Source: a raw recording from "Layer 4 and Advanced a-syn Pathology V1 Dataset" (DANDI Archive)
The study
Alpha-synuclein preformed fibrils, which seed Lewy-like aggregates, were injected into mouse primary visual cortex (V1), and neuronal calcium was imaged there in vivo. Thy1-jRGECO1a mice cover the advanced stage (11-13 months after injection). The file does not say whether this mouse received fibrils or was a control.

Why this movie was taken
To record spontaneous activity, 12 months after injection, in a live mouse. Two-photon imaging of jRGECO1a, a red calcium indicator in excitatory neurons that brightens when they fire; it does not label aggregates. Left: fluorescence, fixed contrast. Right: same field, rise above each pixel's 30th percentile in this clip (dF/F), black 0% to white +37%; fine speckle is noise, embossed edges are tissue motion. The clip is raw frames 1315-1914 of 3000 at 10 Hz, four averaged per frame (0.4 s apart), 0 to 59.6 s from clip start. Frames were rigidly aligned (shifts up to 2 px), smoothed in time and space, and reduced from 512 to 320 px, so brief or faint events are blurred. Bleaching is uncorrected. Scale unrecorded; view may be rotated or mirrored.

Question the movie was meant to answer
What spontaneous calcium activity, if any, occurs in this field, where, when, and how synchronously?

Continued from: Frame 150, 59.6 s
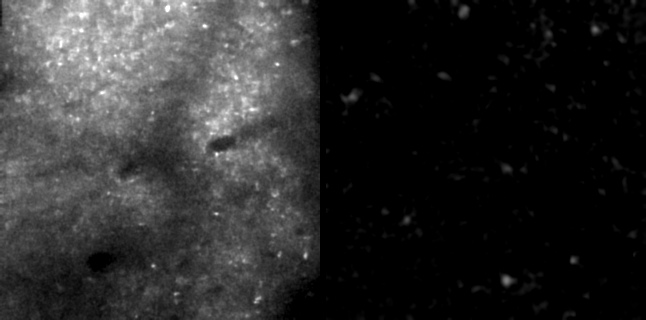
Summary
Excitatory neurons of visual cortex fire when synaptic input brings them to threshold. Spikes admit calcium, jRGECO1a brightens, and the signal falls as calcium is cleared. Here a small, changing subset was active at a time, with near-silent moments between. A soma below the oblique vessel led a burst of about half a dozen sites near 4.0 s, then activity moved among neighbours of a cup-shaped cell (6.0-13.6 s). That cell fired strongly around 18.8 s with few partners. Two population events followed. The first built over about 0.8 s to 24.4-24.8 s, joining cells below the vessel with distant ones in the brighter neuropil; firing then passed to other cells (27.6 s). The second, just as wide, peaked at 29.6-30.0 s. Activity later came in smaller relays (31.6-41.6 s) and short local trains near 43.2, 46.4, 47.2 and 51.2-55.2 s. Only weak sites remained at 59.6 s. Shared input, recurrent excitation and arousal could all contribute; the movie cannot separate them.

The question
The movie answers this largely. Spontaneous activity is clear: compact transients at probable somata, many matched by raw brightening, as in the cup-shaped cell at 18.8 s. They occur mainly below the oblique vessel, where two different somata fire at different times, and in the brighter neuropil, lasting from under a second to about three seconds. Synchrony is mostly low: the mean pairwise correlation is only about 0.01, and nearby sites are no more correlated than distant ones. The exceptions are the events at 24.8 and 30.0 s, when about nine sites were active at once, slightly more than independent firing predicts. A diffuse signal swings by about 14% and rises when more cells are active; the stable puncta do not follow it, so it is probably neuropil and out-of-focus calcium rather than a brightness or focal change. Spike timing and exact cell counts are not resolved. No effect of alpha-synuclein can be inferred: in another fibril model spontaneous activity was raised, but that needed many cells and known controls (PMC8643497).

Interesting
1. The cup-shaped cell was the most active site, clearly active in about a quarter of frames (6.0-13.6, 18.4-20.4, 24.4, 29.2, 31.6 and 46.8-48.4 s), and at rest between most episodes. It may be unusually excitable or strongly driven. Recurrence is fairly certain, its cause unknown. Test: extract motion-corrected, neuropil-subtracted traces from all 3000 frames and later sessions, then make a targeted patch recording.

2. Neuropil and cells rise together: the number of active sites correlates with the neuropil away from them (about 0.56, still 0.47 without the two population events). In V1, neuropil activity is coherent over at least 200 micrometres and far more so than cell firing (PMC5519560), so a common input could reach the whole field while few cells cross threshold. The regions below the vessel and in the brighter neuropil rise together within about 0.4 s, mainly during those two events, so a slow passage between them is not supported overall. The coupling is fairly certain, its source unknown; scattered light from active cells could add. Test: record pupil, running and local field potential, and image axons of candidate inputs.

3. Many bright puncta stayed bright while showing little dF/F (0.0 and 59.6 s). They may be lysosomal indicator, known in Thy1-jRGECO1a mice (PMC6181368), or age-related lipofuscin, rather than active processes. Their stability is moderately certain, their identity a guess. Test: measure emission spectra, image indicator-negative littermates, and stain for LAMP1 and phosphorylated alpha-synuclein.

